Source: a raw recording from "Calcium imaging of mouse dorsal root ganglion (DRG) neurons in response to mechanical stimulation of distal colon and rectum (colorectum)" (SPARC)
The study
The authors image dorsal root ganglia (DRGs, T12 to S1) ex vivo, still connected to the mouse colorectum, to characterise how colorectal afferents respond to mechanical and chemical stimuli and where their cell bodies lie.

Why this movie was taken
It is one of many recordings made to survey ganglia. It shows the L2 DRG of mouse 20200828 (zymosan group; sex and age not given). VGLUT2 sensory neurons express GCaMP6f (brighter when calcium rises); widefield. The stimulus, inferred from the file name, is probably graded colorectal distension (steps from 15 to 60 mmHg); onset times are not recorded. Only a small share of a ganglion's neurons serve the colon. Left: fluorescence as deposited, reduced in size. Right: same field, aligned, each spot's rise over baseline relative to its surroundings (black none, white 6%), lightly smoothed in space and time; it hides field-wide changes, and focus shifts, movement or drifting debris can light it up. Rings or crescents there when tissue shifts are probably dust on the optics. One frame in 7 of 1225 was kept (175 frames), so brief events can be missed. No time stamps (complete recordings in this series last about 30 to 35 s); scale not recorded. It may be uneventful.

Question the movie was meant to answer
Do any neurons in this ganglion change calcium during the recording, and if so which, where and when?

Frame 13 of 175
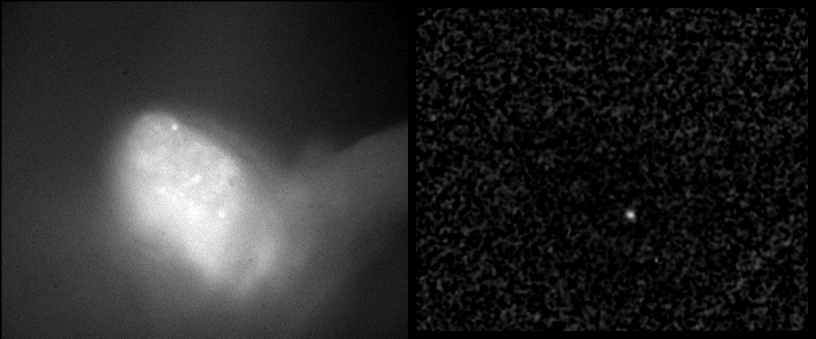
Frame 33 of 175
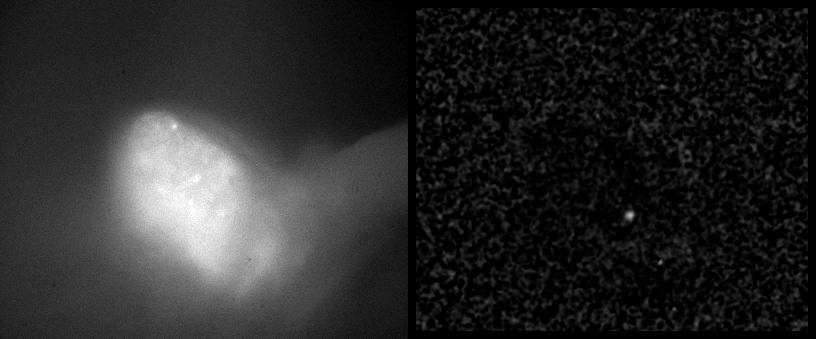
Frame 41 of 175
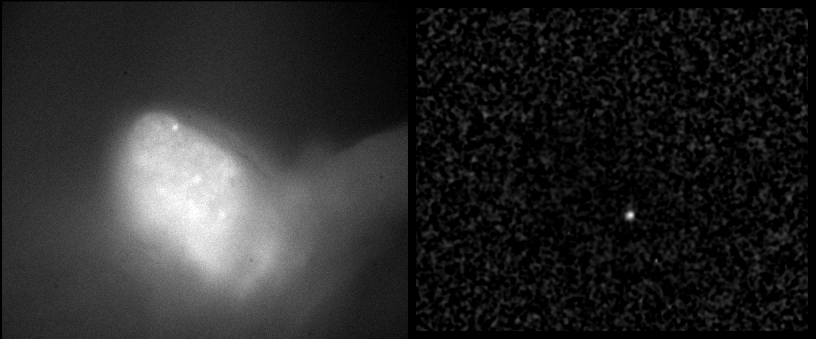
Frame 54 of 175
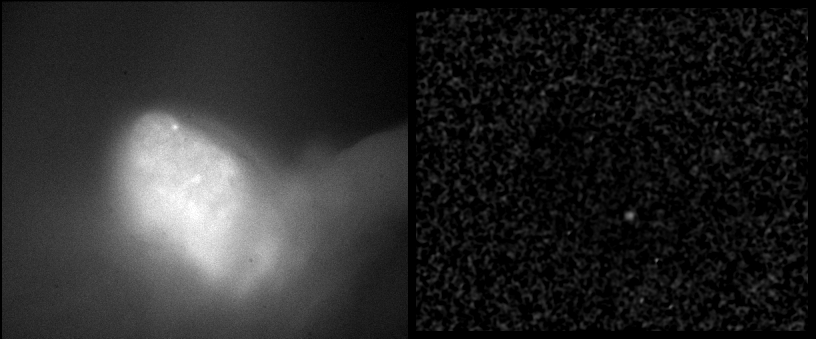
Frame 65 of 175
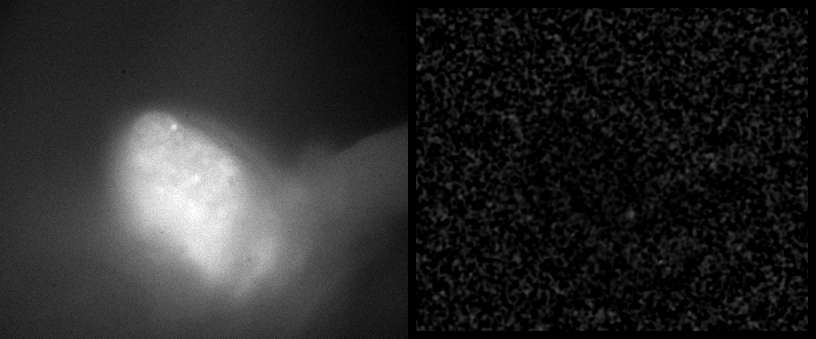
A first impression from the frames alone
A single L2 neuron fires one long bout that does not follow the probable distension steps. Seen: a compact soma-sized rise is present in both the raw fluorescence and the change map by frame 13. It persists through the rest gap (frames 33-40), weakens during the second displacement, and is absent during the third and fourth. Neighbouring somata stay flat, so movement or refocusing is unlikely. Established: in this preparation, distension-sensitive colorectal afferents keep responding as pressure rises. Inference: the pattern fits spontaneous activity, zymosan-related sensitisation, a non-colonic input, or a rapidly desensitising afferent. The earlier notes report the same soma firing after the last step in a companion recording, which favours spontaneous firing.

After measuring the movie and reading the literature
One sensory neuron fires out of step
In one sensory ganglion still wired to a mouse colon, one nerve cell lit up for about ten seconds across the first two of four colon-stretch periods and not in the last two, while in a second recording a cell at the same spot ignored all four and lit up about five seconds after the last, so stretch alone probably does not explain its firing.

A dorsal root ganglion holds the cell bodies of sensory neurons from skin, muscle and viscera; only a few percent serve the colon. In this L2 ganglion one neuron changed its calcium. Did stretching the colon cause it?

The tests that would decide this are missing: no recording without distension, no nerve block, no colon tracing, no matched saline ganglion. What follows rests on two bouts at one site in one mouse.

The event is real. One soma rose about 8% above its surroundings while 270 control spots never varied by more than 3.1%. It is present in raw frames without alignment or smoothing, its centre is stable, and nothing else in the ganglion compares. Tissue displacement recovers the stimulus: four programmed steps at frames 9-31, 41-64, 73-97 and 106-129.

The first reader is right about the sequence, with corrections. The cell switched on at frame 11.5, half a second after step 1, stayed active through the rest gap, peaked again at frame 44 in step 2, and fell away as step 2 ended. It ignored steps 3 and 4. The match to steps 1-2 is better than the reader implied: only 1 of 175 circular shifts does as well, though choosing two steps is post hoc. Against triggering, activity fell before step-1 release and recovered just before step 2 moved the tissue; pressure itself was not recorded.

The repeat recording carries most weight. At the same site a cell gave no response to any of four steps and then fired about 5 s after the last release. A pressure-driven neuron should not do this. But the spot is narrower there, and a test of whether focus explains this was uninformative, so a stacked neighbour is possible (about 25%).

I favour ongoing firing not driven by distension (about 60%), over rapid desensitisation (20%) or indirect drive by gut contraction or flow (15%). Zymosan sensitisation is untested.

The associated paper describes only evoked responses. Spontaneous calcium activity in single DRG neurons is well documented, in 31.5% of neurons in inflamed mice and 10.2% in controls (PMC11017743), so one such cell is ordinary; only the preparation is new. Its use is as a caution: this movie alone might be scored as a low-pressure response, and the repeat argues otherwise. Full-rate traces, an unstimulated recording, nerve block and retrograde labelling would settle it.

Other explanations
1. Distension-triggered, rapidly desensitising afferent (about 20%). For: onset after step 1, second peak in step 2, end at step-2 release, correlation 0.81 with steps 1-2. Against: high activity in the rest gap, no response at higher pressures, 0 of 4 steps in the repeat. Run order is unknown, so desensitisation carried from Lyr2 to Lyr1 could explain the silence, but not the late bout.
2. Indirect gut-driven firing through contraction, traction or flow after filling or emptying (about 15%). For: loose relation to steps is expected. Against: nothing recorded shows contraction; untested.
3. Two stacked neurons, one per movie (about 25%, overlapping the others). For: different widths; blur test did not confirm defocus. Against: offset matches tissue offset within under 1 px; one active site in each movie. Even then, the main-movie template found no step response at this site in Lyr1, provided that cell is visible in that plane.
4. Motion, refocus, debris or processing artefact (under 3%). Against: four similar displacements but signal in two, 270 flat control spots, stable centre, present in unregistered raw frames, and a focal event at the same site in the repeat.
5. Firing of a dissection-damaged cell: not excluded, counted within the 60%.

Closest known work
Nearest: PMC11017743 (opened). In vivo GCaMP6s imaging of mouse L4 DRG. Same: spontaneous calcium transients in single DRG neurons, 31.5% in inflamed and 10.2% in control mice, blocked by lidocaine on the nerve. Differs: paw or joint inflammation, in vivo, L4. Left as new: only the setting, one L2 cell in an ex vivo colon-DRG preparation, with bouts that match the distension steps poorly.
PMC7991386 (opened): same laboratory and preparation; evoked responses only.
PMC6513768 (passages opened): same preparation, L5-S1; no match for spontaneous, ongoing or basal; colon-labelled cells were 3.3% of tdTomato (VGLUT2) neurons, so a non-colonic cell is plausible on numbers.
PMC6288476 (passages opened): splanchnic mesenteric afferents often adapt rapidly to distension; supports rival 1.
PMC3791392 (passages opened): ongoing calcium transients in colon afferent endings, but under maintained stretch.

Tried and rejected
Lyr1 and Lyr2 as simultaneous focal planes: rejected. Motion, focus, dust: rejected. Could our processing have made it? Alignment and smoothing: no, it is in unregistered, unsmoothed raw frames. Keeping 1 frame in 7 cannot create a 50-frame bout but hides single spikes and limits edge timing to about one frame. Background division: the control spots stay flat. The deposited stack was also reduced in size, which cannot add a local rise.
Other responsive L2 neurons: none clear; step-tied signals of ~1% sit at bright edges or dust.
Positive control for step-following cells is weak: of 7 S1/L5 sites tested, S1 258,280 gave a graded rise (0.5, 1.4, 1.9, 2.2%) and S1 260,243 a smaller one (0.7-1.6%), motion not excluded; S1 199,273 and the 4 L5 sites showed no clear graded response after background correction.
Same-cell blur test: symmetric and at the edge of its search range, so uninformative.
Ten literature searches returned no spontaneous bouts in ex vivo colon-DRG imaging.

